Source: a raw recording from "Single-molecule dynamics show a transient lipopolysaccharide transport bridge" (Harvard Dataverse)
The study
The authors film single dye-labelled subunits (LptA, B, C, D or E) of the machine that carries LPS from the inner to the outer membrane of bacteria (inferred to be live Escherichia coli), under several conditions.

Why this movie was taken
It is one of many recordings collected to track single molecules, not chosen for an event. The cells carry an arabinose-inducible LptC-LptA fusion; this is the control without arabinose. Yellow to white: LptB, the cytoplasmic ATPase of the inner-membrane complex (subunit inferred from strain numbers; tag and dye unknown). Blue: cell bodies, from one inverted phase-contrast still taken about 15 s earlier and repeated in every frame, so it cannot show change and may be offset. TIRF lights only the side of each cell next to the coverslip. 150 frames, 0.10 s apart, 0 to 15.2 s, the start of a 41 s recording; no stimulus recorded. Spot-rich 30.7 µm crop, 0.080 µm per pixel, smoothed, static background subtracted, fixed contrast; no bleach or drift correction. Spots may vanish by bleaching, blinking or leaving the lit zone; some may be dye on the glass. Brightness and spot counts are not comparable between movies.

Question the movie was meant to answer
How do single LptB molecules move in these cells without fusion induction, for comparison with induced cells?

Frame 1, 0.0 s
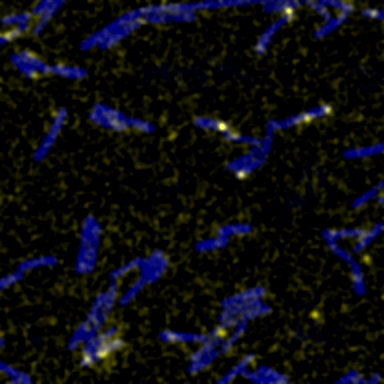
These rod-shaped cells, inferred to be live E. coli, must keep supplying LPS to the outer leaflet of their outer membrane. In work on the Lpt machine, an LptB dimer in the cytoplasm hydrolyses ATP to drive LptF and LptG, which extract LPS from the inner membrane and pass it through LptC to a periplasmic bridge of LptA, then to LptD and LptE in the outer membrane. LptB never crosses the inner membrane, so its motion reports on what it is attached to. A complex joined to the outer membrane by a bridge should be nearly stationary, an unbridged one should diffuse in the inner membrane, and free LptB should move fast enough to blur. The recording probes that mix without arabinose, when the LptC-LptA fusion should be largely absent.

At this moment a few cells carry compact LptB spots, some near a pole and some along the cell length, while many cells show none. One cell in the lower-left cluster has spots plus a more extended haze, possibly several overlapping or moving molecules. Compact spots suit slow or held LptB, but a single frame cannot establish mobility. At least one spot lies away from any cell and is probably dye on the glass.

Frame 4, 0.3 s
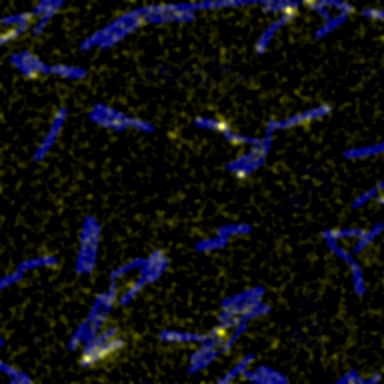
Several LptB molecules are holding position while others are lost from view, so the uninduced cells already show more than one behaviour. The spots in the central cell, at the nearby cell pole and among the lower cells shift by no more than about 0.1 µm over 0.3 s. Freely diffusing LptB would spread across much of a cell in that time, so these molecules are probably tied to the inner-membrane complex. A slowly diffusing, unbridged complex could move just as little over so short a time, so a bridge to the outer membrane is not shown.

In the lower-left cell, the polar spot stays while the inner one spreads along the cell axis within a persistent haze. This fits mobile LptB beside a held molecule, though overlapping molecules could look similar. Two spots in the cell right of centre fade in place, as does the off-cell spot. Bleaching or blinking is likely for these, with no sign of release.

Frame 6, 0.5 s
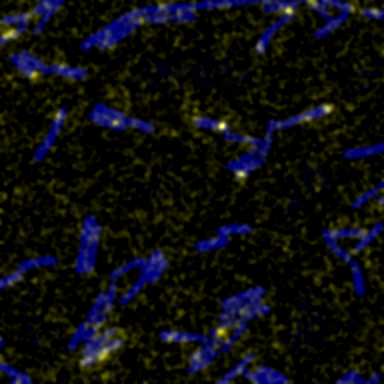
Uninduced cells continue to show two kinds of LptB behaviour: some molecules stay fixed over 0.2 s, while others probably move along the cell or drop out of view. The bright LptB spot in the central cell, the one at the pole below it and the one near the top edge keep their positions. This fits LptB in a slow or held complex, but it does not distinguish a bridge from slow membrane diffusion.

Beside the central cell, a dimmer signal appears roughly 1 µm farther along its neighbour and weakens. One mobile LptB could do this, but that is fast for a membrane complex, so free LptB or two different molecules are possible.

In the lower-left cell, the polar spot disappears by 0.4 s while the inner patch and haze remain. My earlier "held" label for it rested on only 0.3 s of persistence; bleaching, blinking or departure could explain its loss. LptB signal strengthens at the tip of the right-hand cell, but its arrival route is not visible.

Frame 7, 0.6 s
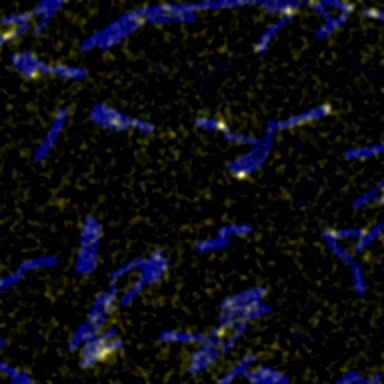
The slow LptB population persists in these uninduced cells: the molecules in the central cell, at the pole below it and at the tip of the right-hand cell shift by less than about 0.1 µm in this interval. The first two have now shown no obvious drift for about 0.6 s. An inner-membrane complex diffusing at, say, 0.02 µm²/s would typically wander about 0.2 µm in that time, so their stillness begins to favour tethering, though two molecules cannot rule out slow or confined diffusion.

In the lower-left cell, the inner LptB patch brightens and stretches along the cell axis as signal toward both ends weakens. Mobile LptB may be passing near a slower molecule, but overlapping molecules or fluctuating emission fit equally well, and no single path can be followed.

LptB near the upper pole of the isolated left-hand cell falls within one frame from its brightest so far to the faint level it also had at 0.1 to 0.2 s. A faint emitter fluctuating in place, perhaps a slow complex deep in the lit zone, fits at least as well as a loss, so neither departure nor complex disassembly is shown.

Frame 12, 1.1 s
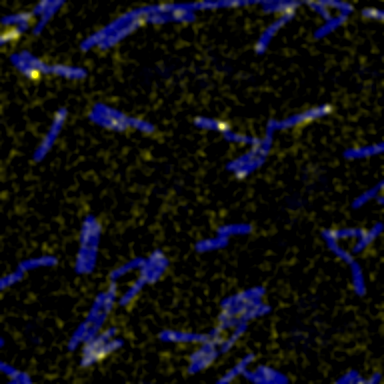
The slow LptB population persists: the molecule in the central cell has now stayed within about 0.1 µm for 1.1 s, and the one at the right-hand cell tip barely shifts over this interval. The slow membrane diffusion assumed earlier would typically carry a complex about 0.3 µm in 1.1 s, so the central molecule looks more like tethered or confined LptB, though a bridge is still only inferred.

Farther along the right-hand cell, about 1.8 µm from the tip, a weaker LptB signal varies in brightness but stays lit within about 0.1 µm of one site. This cell therefore probably holds two slow molecules, and nothing in it yet requires a mobile one.

At the edge of the upper-left cell, a dim LptB spot nearly doubles in brightness without moving between 0.9 and 1.1 s. A second labelled LptB may have joined it, but no approach is visible; dye recovery, movement deeper into the lit zone or dye on the glass are alternatives. The pole molecule below the central cell also keeps its place, and its slight dimming is no more than its usual frame-to-frame variation.

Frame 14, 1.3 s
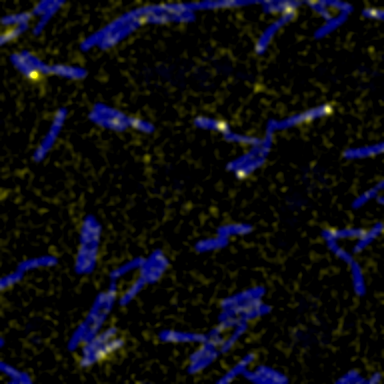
The held LptB population persists without induction. The molecules in the central cell and at the right-hand cell tip stay within about 0.1 µm, so the central one has now been nearly still for 1.3 s. The pole molecule below the central cell keeps its place too; its brightness varies from frame to frame without any lasting step that would report the loss of a dye.

In the adjoining cells left of centre, LptB flashes into view in the narrower cell at 1.2 s and is still there at 1.3 s. The weaker LptB in its wider neighbour, about 1.7 µm away, stays lit at its own site meanwhile, so this is not one molecule jumping between cells. A slow LptB in the wider cell is joined in view by a second molecule, through dye recovery, entry into the lit zone or arrival.

In the lower-left cell, the compact LptB patch becomes a dim streak, then separate concentrations spanning about 1.3 µm toward one end. Several molecules probably share this cell, some mobile, but their identities cannot be followed between frames.

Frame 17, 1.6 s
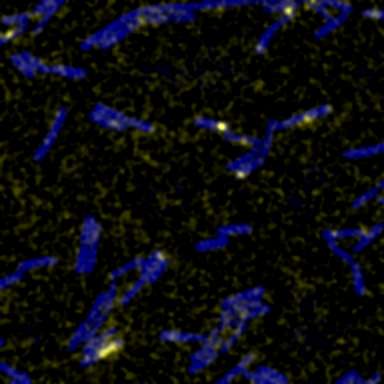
The cells still show held and mobile LptB together, and one apparent assembly event now looks doubtful. The spot at the edge of the upper-left cell stays fully bright to 1.4 s and is gone at 1.5 s with no dimmer remainder. Two LptB dyes would usually go out in two steps, so this weakens my suggestion that a second LptB had joined: a single emitter that brightened and then bleached or blinked, possibly on the glass, fits better.

The central molecule stays nearly still through 1.6 s with only slight changes in brightness, which adds to the case for tethering or confinement. In the right-hand cell, the tip molecule fades in place over about 0.3 s, while the LptB about 1.8 µm inward stays lit at its own site. Both were already present, so this is not a transfer.

In the lower-left cell, LptB signal reaches one end at 1.4 s, then concentrates by 1.6 s into a bright streak over 1 µm long. One molecule spanning that within a frame would be too fast for a membrane complex, so several overlapping molecules or free LptB are likelier.

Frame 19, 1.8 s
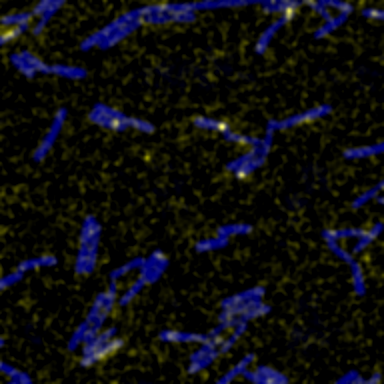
LptB in the lower-left cell disperses within about 0.1 s, making fast-moving molecules the best reading of its haze. The bright streak becomes a dimmer band along most of the cell by 1.7 s and stays spread at 1.8 s, with only a weak concentration left. Redistribution over roughly a micrometre in one frame is too fast for a membrane complex, so this cell probably holds several free cytoplasmic LptB molecules. Bleaching of a bright molecule over an existing haze could contribute, since the signal also weakens. The weak concentration sits at the inner site that has been brightest on average since the start, so a slower LptB may still lie within the haze.

By contrast, LptB in the central cell stays within about 0.1 µm for 1.8 s, and the pole molecule below it also remains in place, extending the case for tethering or confinement. In the wider cell left of centre, a dimmer LptB also keeps its site without a dark spell. The right-hand tip molecule is no longer visible, probably through bleaching or blinking; its departure cannot be excluded.

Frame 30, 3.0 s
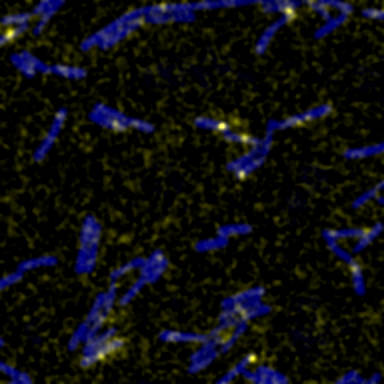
The cells keep a very stable LptB population while a neighbouring molecule probably takes a short step, a useful internal comparison. LptB in the central cell remains within about 0.1 µm after 3.0 s, as do the pole molecule below it and the one near the top edge, where the slow diffusion assumed earlier would typically give about 0.5 µm. Tethering or strong confinement is now more convincing, though a bridge remains inferred. In the cell adjoining the central one, dim LptB keeps its place until 2.6 s, then lies brighter about 0.3 µm away by 2.8 s, mostly across the width of the cell. This could be a complex that was briefly held and then moved, or two molecules alternating in emission.

In the lower-left cell, LptB concentrates toward one end at 2.4 s, spreads again, then forms a compact spot by 3.0 s at the inner site it marked at 1.8 s. Its return there favours a slower molecule within the fast haze. LptB also comes into view at a lower cell's tip, reaching full brightness about 0.2 s after a faint signal at 2.7 s and then staying put; arrival or dye recovery could explain it.

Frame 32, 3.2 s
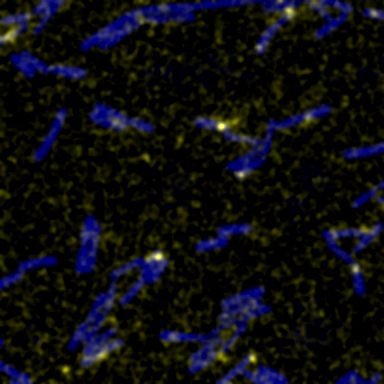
LptB comes abruptly into view at one cell pole while the held molecules elsewhere stay put, so part of the visible population turns over within single frames. In the wider cell of the left-of-centre group below the middle, only a faint signal marks the upper pole at 3.0 s, but bright LptB is there at 3.1 s and stays in place at 3.2 s, with a side extension. Fast LptB captured by a slow complex is possible, but dye recovery or entry into the lit zone needs no binding. A spot appearing off the cells at 3.2 s shows that sudden appearance alone is not recruitment.

In the cell adjoining the central one, the LptB that may have stepped dims sharply at 3.1 s, but faint signal remains near its new site at 3.2 s, so it need not have left. LptB in the upper-left corner cell shifts about 0.3 µm, then spreads along the axis, probably mobile. The lower-left cell's compact LptB stretches again, as expected with fast LptB around its inner site. Central LptB remains still at 3.2 s, and the LptB at the lower cell's tip has kept its place for about 0.4 s.

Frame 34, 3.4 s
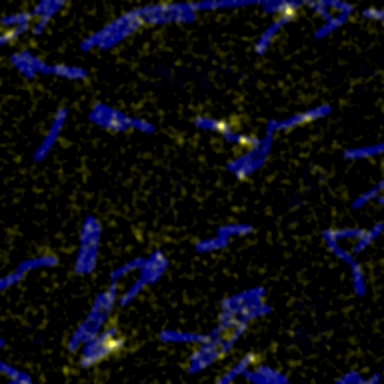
LptB in the lower-left cell gathers into a bright compact spot near one end, the clearest change here. At 3.2 s its brightest signal lies about 1.3 µm away; by 3.3 s the new spot is present, and it barely shifts by 3.4 s. Weak signal remains near the old site at 3.3 s, so this need not be one molecule moving. Fast LptB briefly captured by a membrane complex is possible, but so is recovery of a slow molecule's dye, and 0.1 s of stillness is too short to show binding.

The bright polar LptB left of centre is back to a faint signal by 3.3 s, after only two frames, which weakens my suggestion of stable capture. In the cell adjoining the central one, LptB brightens again from 3.3 s within about 0.2 µm of where it was at 3.0 s, so a dim spell fits better than loss and fresh arrival. Central LptB stays in place at full brightness through 3.4 s, extending the case for tethering or confinement, and the LptB at the lower cell's tip also holds its position.

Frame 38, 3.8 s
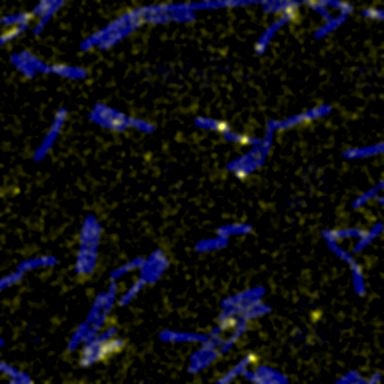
LptB in the lower-left cell is briefly held and then lost as a compact signal. The spot that formed at 3.3 s stays within about 0.1 µm through 3.6 s, longer than I could credit before, and too still for free LptB. By 3.7 s only a diffuse patch remains near that end, and by 3.8 s a streak over 1 µm long lies along the cell. Short-lived binding to a membrane complex followed by release would look like this, but so would a slow molecule bleaching or blinking amid fast LptB that was there all along. The spreading signal therefore cannot be assigned to the molecule that had been held.

LptB in the central cell, now nearly still for 3.8 s, in the adjoining cell since 3.3 s, and at the lower cell's tip for about 0.9 s contrasts with this turnover. The top-edge molecule also keeps its place, with no lasting change in brightness. In the lower middle cluster, a blurred LptB patch has come into view and shifts by up to about 0.4 µm between frames from 3.5 to 3.8 s, as a mobile molecule would.

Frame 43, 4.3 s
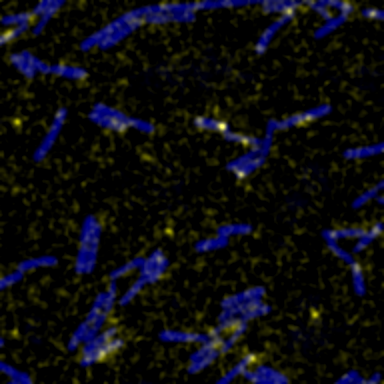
LptB in the cell adjoining the central one now moves like an inner-membrane complex rather than a held one. Its spot shifts about 0.3 µm along the cell by 4.0 s, dims, reaches nearly 0.5 µm by 4.2 s, then lies near its starting point at 4.3 s. The central molecule and the pole molecule below it stay within about 0.1 µm, so stage drift cannot explain this. The gradual outward steps imply roughly 0.1 µm²/s, close to the 0.13 µm²/s measured for the inner-membrane protein TatA (PMC4276291). That is faster than the 0.02 µm²/s I assumed, so the stillness of the held molecules counts for more. The return of over 0.3 µm in one frame is long for that rate, so two molecules alternating in emission remain possible.

In the lower middle cluster, diffuse LptB becomes a compact spot at 4.0 s, stays put through 4.2 s and blurs by 4.3 s, as a mobile molecule that pauses would. The lower-left cell gathers LptB at its inner site for one frame at 4.0 s, spreads it, then shows some there again at 4.3 s. An off-cell spot also fades and recovers in place, so blinking remains a rival.

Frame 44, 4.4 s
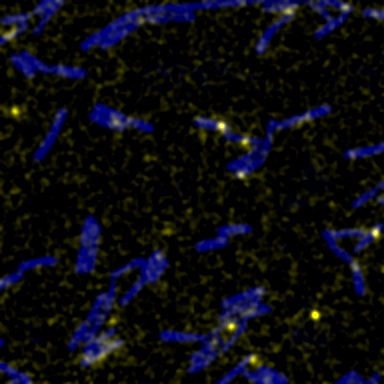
LptB in the lower middle cluster becomes compact again after the blur at 4.3 s, about 0.25 µm from its 4.2 s position. One mobile LptB that looks sharp when it pauses and blurred when it moves would do this; a slow molecule with fluctuating emission, or a second molecule, remains possible while the displacement is so small.

In the lower-left cell, the compact signal at the inner site gives way to a band along the cell, as expected where fast LptB surrounds any slower molecule. In the triangular group near the right edge, LptB becomes bright and compact about 0.3 µm from a dimmer signal in the previous frame; a mobile complex or a second molecule could explain this.

LptB in the central cell, its neighbour and the pole below stays in place. A spot outside the cells lies about 0.9 µm from its 4.3 s position, so loose labelled material or alternating emitters can mimic fast movement.

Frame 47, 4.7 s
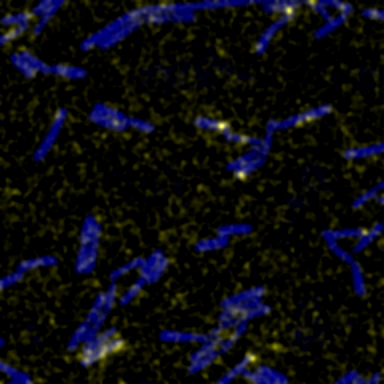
LptB in the lower-left cell rearranges again, and by 4.7 s it lies in several separate concentrations along the cell, one close to a pole. It was a band at 4.4 s and a mid-cell patch at 4.5 s. At least three simultaneous concentrations strengthen the view that several molecules share this cell, so gatherings here need not be one molecule being captured and released.

In the lower middle cluster, the compact LptB shifts in successive steps by nearly 0.5 µm between 4.4 and 4.6 s and dims as it goes. This is the pace of an unbridged membrane complex, whose light blurs while it moves; a fading dye over a moving pool is less likely.

In the triangular group, one LptB shifts about 0.4 µm along its cell by 4.5 s and is then lost. The bright one nearby fades as light strengthens about 0.9 µm away, at a site that was already faintly lit, so these are different molecules. At the group's far corner, LptB held within about 0.1 µm since the start goes out in one step by 4.6 s without moving away, probably by bleaching.

The central and pole molecules remain in place at 4.7 s, while the neighbouring LptB dims without moving.

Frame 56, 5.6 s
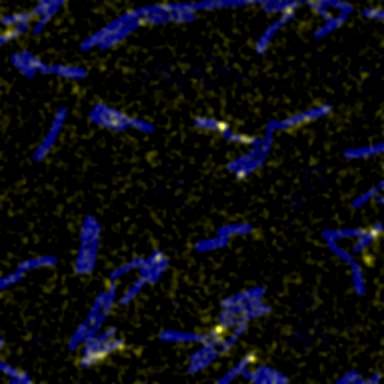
One LptB in the lower middle cluster travels and then appears to stop, the clearest candidate so far for a mobile complex becoming held. From the patch seen at 5.0 s it advances about 0.6 µm in small steps by 5.4 s, faint and blurred, then brightens at 5.5 and 5.6 s as it settles within about 0.1 µm. Joined to its earlier movement, it has covered about 1 µm since 4.4 s. Capture by a bridge to the outer membrane would look like this, as would any other confinement, and 0.2 s of stillness is too short to decide. It lies where cells adjoin, but dye already fixed on the glass would not have travelled there.

LptB in the cell adjoining the central one, faint at 4.9 and 5.0 s, returns within about 0.3 µm of its old site, then shifts about 0.4 µm along the axis by 5.6 s, as expected of a complex diffusing in a limited stretch of membrane. The central molecule is nearly still for 5.6 s, like the pole molecule below.

In the triangular group, LptB appears about 0.9 µm from the 4.7 s spot and stays close by through 5.6 s; the lower-left cell's signal keeps redistributing.

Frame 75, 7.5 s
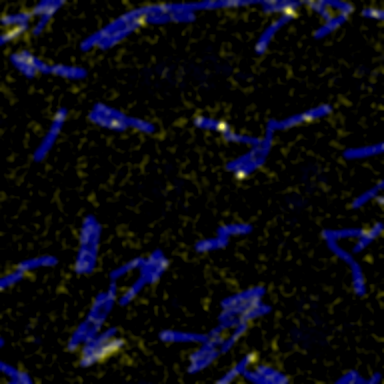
The LptB that travelled through the lower middle cluster now stays where it stopped, which strengthens the reading of a mobile molecule becoming held. It keeps within about 0.1 µm of its 5.5 s site for most of the next 1.5 s, with dim spells near 6.5 and 6.8 s, before fading out by about 7.2 s. Diffusing at its earlier pace, roughly 0.1 µm²/s, it would typically have wandered about 0.8 µm. A lasting link to the outer membrane is possible but unseen, and confinement or a second molecule at that site would look alike. Its final loss may be bleaching.

The right-hand cell's inner LptB stays lit at one site. Its tip, dark from about 1.7 s, is faintly lit again at 6.5 and 6.9 s at its original position. Blinking or movement in depth explains this most simply; fresh LptB reaching a lasting complex would look the same.

LptB in the central cell stays nearly still to 7.5 s, when the slow diffusion first assumed would typically give about 0.8 µm; its neighbour's signal fades by about 6 s. The lower-left cell keeps redistributing LptB, consistent with a mobile pool.

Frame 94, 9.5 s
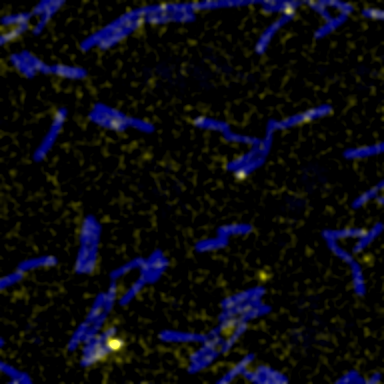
Two long-held LptB molecules go out in single steps without moving away, which is how one bleaching dye behaves. The molecule at the lower cell's tip, in place since 2.9 s, is lost just after 8.4 s; the central molecule, in place from the start, is still bright at 8.8 s and absent from 8.9 s onward. Neither leaves a dimmer remainder. Unseen release cannot be excluded, but a released complex diffusing in the membrane should have stayed visible nearby. The pole molecule below the central cell remains in place.

In the lower-left cell, LptB forms two concentrations near one end, about 0.6 µm apart at 9.3 s, which give way by 9.5 s to one very bright, compact spot while the long-lived inner concentration fades. The cell's total LptB light rises by roughly a third or more, so the spot is not simply the visible haze gathering. Two labelled molecules meeting is a possibility; dye recovery or entry into the lit zone must contribute.

In the lower middle cluster, a dim LptB patch shifts about 0.5 µm between 8.2 and 9.5 s, a pace plausible for an unbridged membrane complex. A new off-cell spot at 9.5 s again shows that appearance alone is not recruitment.

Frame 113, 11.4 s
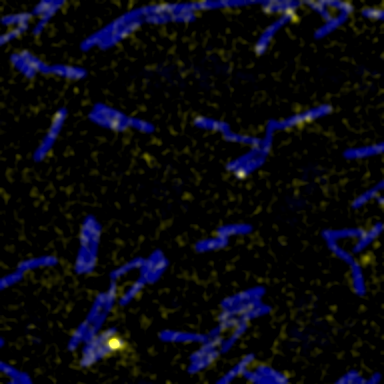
The very bright LptB signal in the lower-left cell stays compact and within about 0.1 µm from 9.5 to 11.4 s, so it is no longer a brief gathering. It lies inside the cell outline near one end and is about twice as bright as a single held spot. That suggests two or a few labels together, for instance both LptB subunits of one complex or two neighbouring complexes, rather than a large cluster. Its stillness fits LptB that has joined a held complex, while haze remains in the rest of the cell; dye on the glass below cannot be excluded.

The pole molecule below the central cell still holds its place after 11.4 s, supporting tethering or confinement. The central molecule does not visibly return, making bleaching likelier than a short dark spell. In the lower middle cluster, the LptB patch fades into diffuse signal by 10.1 s.

A spot just off the triangular group disappears by 9.8 s and returns at the same site by 11.1 s, so recurrence alone does not identify a membrane complex.

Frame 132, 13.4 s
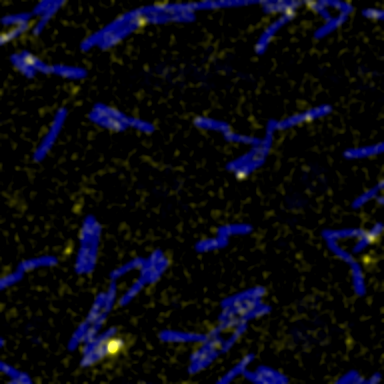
One LptB in the upper-left group moves back and forth like an unbridged complex diffusing in the inner membrane. From about 11.6 s it advances roughly 1.2 µm by 12.2 s, lingers, then returns about as far by 13.3 s, in steps mostly below 0.4 µm. It can be followed through nearly every frame, so one molecule is likelier than a pair alternating in adjoining cells. Its pace, about 0.1 µm²/s, resembles the 0.13 µm²/s reported for inner-membrane TatA (PMC4276291), and the held pole molecule below the central cell shows that the field itself is steady to 13.4 s.

The very bright LptB in the lower-left cell stays put to about 12.2 s, then shifts about 0.4 µm along the cell by 13.1 s, when it is briefly dimmer and uneven, and partly returns by 13.4 s. A few labels moving slightly apart and together would do this, as would a loosely held complex.

In the isolated left-hand cell, faint LptB near the upper pole brightens for about 0.3 s at 13.0 s and is then lost. In the long upper cell, LptB dark near 12 s returns at its site by 12.8 s, probably by blinking. The right-hand cell's inner LptB remains lit.

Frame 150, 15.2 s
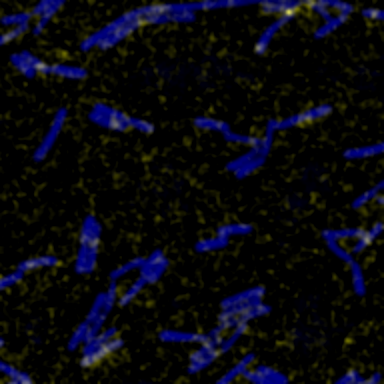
The upper-left LptB moves off again, adding to the clearest case of one molecule behaving like an unbridged complex in the inner membrane. It advances about 1 µm by 14.3 s, then dims but is still visible near there at the end. With its earlier journeys it has now been followed for about 4 s at roughly 0.1 µm²/s, without settling for long, though adjoining cells keep its exact cell uncertain.

The pole molecule below the central cell is lost after 13.7 s in one step without moving away, probably by bleaching, having been held throughout until then. LptB in the long upper cell vanishes and returns at its site at 14.9 s, as blinking would produce.

The bright LptB in the lower-left cell moves about another 0.5 µm along the cell by 14.1 s, then appears as two spots about 1 µm apart along the axis at 14.2 s, and both are lost by 14.4 s, leaving the haze. Two or a few labels that separated before bleaching or dispersing fit this better than a single complex or an aggregate fixed to the glass. Held, membrane-like and fast LptB thus probably coexist without induction, though bridges remain inferred.

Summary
In work on the Lpt machine, LptB in the cytoplasm hydrolyses ATP so that LptF and LptG can extract LPS from the inner membrane and pass it over an LptC-LptA bridge to the outer membrane. LptB's motion therefore reports what it is attached to. In these uninduced cells, several LptB spots stayed within about 0.1 µm: the central one to 8.8 s, one at a lower cell's tip from 2.9 to 8.4 s, the pole molecule below the central cell to 13.7 s, and one near the top edge throughout. The first three went out in single steps without moving, probably by bleaching. Other LptB moved at roughly 0.1 µm²/s, like an unbridged membrane complex: in the lower middle cluster (3.5 to 5.4 s), beside the central cell (to about 6 s) and in the upper-left group (11.2 to 15.2 s). The lower-left cell held a haze that rearranged over about a micrometre within 0.1 s, probably fast, free LptB, around a slower inner spot to about 9 s. A spot about twice as bright as the others then formed in that cell, split in two at 14.2 s and was lost.

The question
The movie answers this partly. Without induction, LptB probably shows three behaviours: held, membrane-like and fast. Held LptB is the clearest, since its displacement did not grow over time, whereas the mobile molecules covered 0.4 µm or so in 0.4 s. Outer-membrane proteins are reported to be immobile (PMC11912417) and an inner-membrane protein to diffuse at 0.13 µm²/s (PMC4276291), so held LptB fits bridged complexes, but stillness does not prove a bridge. Of tracks lasting at least about 1 s, 20 of 39 were held here, 35 of 96 in another uninduced recording and 30 of 61 in one induced recording. These overlap, and blinking, overlap, dye on the glass and blurring of fast molecules bias them, so no effect of the fusion can be judged from them.

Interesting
1. One LptB in the lower middle cluster moved about 1 µm, then stayed within about 0.1 µm from 5.5 to about 7 s. It may be a complex caught forming a bridge, but confinement or a second molecule would look alike. Confidence is moderate that it slowed, low on why. Two-colour tracking with LptD, or the same search after LptA depletion, would test it.

2. The lower-left cell carries far more mobile LptB signal than its neighbours. It may make more LptB than its complexes can bind, or have taken up more dye, perhaps through a damaged envelope. The difference is clear, its cause unknown. Measuring total LptB per cell, free-dye controls and a viability stain would separate these.

3. Several long-held LptB spots lie at or near cell ends (pole below the central cell, lower tip, right-hand tip). Bridges might favour poles, or poles might confine complexes. With so few spots and a slightly offset cell image, confidence is low. Mapping many tracks onto cell outlines, with LptA depletion to remove bridges, would test it.

